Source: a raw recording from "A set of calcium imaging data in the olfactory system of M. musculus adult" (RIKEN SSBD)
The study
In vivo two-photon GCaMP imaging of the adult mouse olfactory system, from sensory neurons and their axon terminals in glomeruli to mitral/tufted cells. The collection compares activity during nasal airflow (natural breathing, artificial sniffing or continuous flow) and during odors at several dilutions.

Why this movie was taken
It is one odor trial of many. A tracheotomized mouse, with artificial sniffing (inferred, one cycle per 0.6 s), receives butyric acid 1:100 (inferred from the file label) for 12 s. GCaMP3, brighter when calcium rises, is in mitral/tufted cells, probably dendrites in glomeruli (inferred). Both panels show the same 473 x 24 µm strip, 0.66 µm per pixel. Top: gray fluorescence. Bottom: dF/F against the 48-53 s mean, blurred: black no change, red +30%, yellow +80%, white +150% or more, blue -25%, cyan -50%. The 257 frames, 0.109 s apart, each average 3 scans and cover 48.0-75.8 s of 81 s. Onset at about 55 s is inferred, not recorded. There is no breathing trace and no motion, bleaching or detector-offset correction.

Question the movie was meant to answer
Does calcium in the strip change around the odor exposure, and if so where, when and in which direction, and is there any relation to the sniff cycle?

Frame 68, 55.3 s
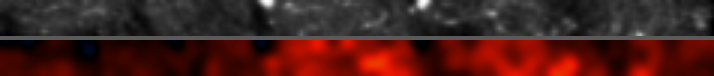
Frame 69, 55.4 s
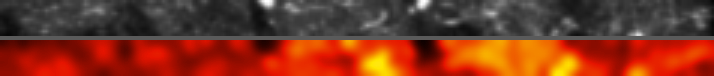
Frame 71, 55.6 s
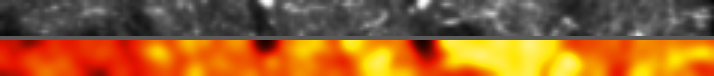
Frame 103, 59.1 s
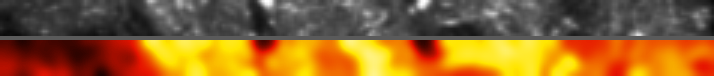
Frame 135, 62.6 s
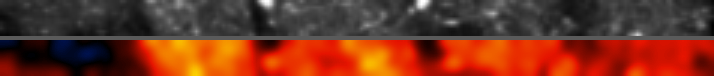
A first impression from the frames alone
The glomerulus that joins last also shuts off last, which does not fit a simple receptor-affinity difference. Frames: at 55.3 s the two central territories reach 20-35% while this one reaches only 5-10%. It catches up by 55.6 s, builds smoothly to about 100% by 56.8 s with small ripples, and still rises with sniffs 8 s after the others lose odor drive. Inference: a high-affinity receptor should switch on early and off late, and a low-affinity one late and off early. Late on plus late off looks more like a slow filter, such as slower odor arrival and clearance at its sensory neurons, or recurrent or external-tufted excitation within the glomerulus. The summary reports that the persistence repeats in other trials; whether the late onset repeats is not stated.

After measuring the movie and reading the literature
A slightly late glomerulus that stays on longest
In 4 of 4 trials in one mouse field, one odor-responsive patch of the olfactory bulb rose a few hundredths of a second after its neighbours, built up over several sniffs and stayed active for seconds after they had shut off; why it does so could not be tested here.

What could not be tested comes first: no dilution series, sensory-terminal movie, clean-air control or second animal was available, so the cause of this timing is untested. Everything below concerns one field, four trials.

The first reader singled out the patch left of the first bright spot (B) as last on and last off. Last off is plain, in 4 of 4 trials. B falls halfway at 68.7-69.8 s while every other territory does so by 68.0 s. It keeps 53-63% of its late-odor signal at 68.5-70 s, against about 10% in the central patch C and less than baseline in the bright patch D. It is still raised after 73.5 s, when the others are below baseline. Indicator kinetics do not explain this, since D rises higher and decays within about half a second.

Last on is weaker. At 30% of the first-sniff rise B trails all four neighbours in 4 of 4 trials, but beyond two standard deviations in 4 of 4 only against C (59-94 ms); against A, D and E it is 2 of 4 each. Fitted separately, its start against D lies within error, and during steady odor its sniff phase is latest in only 1 of 4 trials. The lag is thus partly C being early and partly B rising slowly: its first sniff reaches about half its peak. Frame averaging blurs absolute time but affects all patches alike.

The claim of sniff responses 8 s later is narrowed. The ripple is raised for about 6 s in 3 of 4 trials, less in this movie, and by the end is near its pre-odor size.

Does this exclude affinity? By inference it excludes simple low affinity, whose offset should be early. It does not exclude a sensitive receptor still seeing residual odor, because tens of milliseconds of lag can arise from nasal position, adaptation or inhibition. A single slow filter is disfavoured: 0.02-0.3 s suits onset, 1.2-2 s suits offset. It is not excluded, because one filter still explains at least 90% of the variance. Post-odor sniff phase does not decide, since D shifts in the same direction.

In print, glomerulus-specific onset over about 150 ms, slow facilitating rises and prolonged returns after odor, and mitral/tufted responses outlasting sensory input are all known. What is left as new is only their pairing in one glomerulus. The probable source paper was not readable. I judge this a repeatable new case of a known kind, with the onset overstated and the mechanism unresolved.

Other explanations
1. Residual odor or slow clearance acting on a sensitive receptor (about 35%). For: high affinity predicts late off; an onset lag of tens of ms could come from nasal position, adaptation or early inhibition (inference), so 'late on' does not exclude affinity. B's sniff ripple is above its pre-odor size for 4-6 s in 3 of 4 trials, about 3-4 s in main. Neutral: B's sniff phase moves 44-138 ms earlier after offset in 4 of 4, but D moves 49-90 ms earlier too. No dilutions to test.

2. Pure low affinity (about 5%): predicts early off; contradicted in 4 of 4.

3. One slow arrival-and-clearance filter (about 15%): disfavoured by the onset/offset mismatch, not excluded; nonlinear mucosal sorption could rescue it.

4. Artefact (about 5%). GCaMP3 kinetics: D has a larger peak yet decays with tau about 0.4-0.5 s, against 2.2-3.2 s in B. Averaging of 3 scans and smoothing blur absolute latency, but equally for all ROIs, so they cannot make B lag C or keep only B on; likewise the excerpt and the baseline window. ROIs share rows, so line time does not create a lag if x is the fast axis (assumed). An unknown black level rescales dF/F but leaves normalised crossings unchanged. The clipped, 8-bit, gamma-coded panel and out-of-focus mixing could distort small lags.

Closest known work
Nearest opened: PMC8059884 (passages). Glutamate onto mitral/tufted dendrites shows glomerulus-specific latencies, slow 'facilitating' rises and 'prolonged increases that returned slowly to baseline after odorant offset', correlated with calcium; butyric acid is in its odor list. Left as new here: only the pairing, in one glomerulus, of a small late rise with a long tail during a 12 s odor; I saw no passage describing that pairing, but read passages, not the whole paper.

PMC6397951 (opened, passages): onset latency set mainly by the glomerulus, over about 150 ms; some glomeruli prolonged after odor or peaking after it. Differs: juxtaglomerular cells.

PMC6597857 (opened, passages): artificial inhalation; mitral/tufted latency and duration more diverse than sensory input, some outlasting it, source of drive unknown. Differs: inhalation-triggered averages at low rate.

PMC6768483 (opened, passages): regional fast and slow sensory responses, speed not explained by amplitude. Differs: sensory terminals, rise time.

Patterson 2013 PMC3761593 (odor afterimage) and Spors 2006 PMC6674558: not openable, known by title only. Matsumoto 2009 (persistent mitral discharge): title only.

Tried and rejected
- One low-pass filter of C or D driving B: onset and offset want different time constants, though the overall fit is still 0.90-0.94.
- Prompt-plus-slow model: hardly better, unstable parameters.
- Phase advance after offset as proof of airflow drive: D advances too.
- Hinge-plus-exponential onset fit: rise constants poorly constrained; start of B not separable from D.
- Steady-odor phase as support for 'last': B latest in only 1 of 4.
- Thresholds set on the overall peak: larger lags (B minus C 94-132 ms at 30%), but they mix onset with multi-sniff build-up, so not used for latency.
- 10% threshold: dominated by pre-odor sniff ripple except against C.
- Small amplitude as the cause: B's first sniff exceeds C's in 3 of 4 and 1.78 against 1.44 in the fourth, i.e. 4 of 4.
- My first draft said B's sniff ripple lasts about 4 s; a check shows about 6 s in 3 of 4 trials.
- E as a comparison is weak: it has spontaneous events.

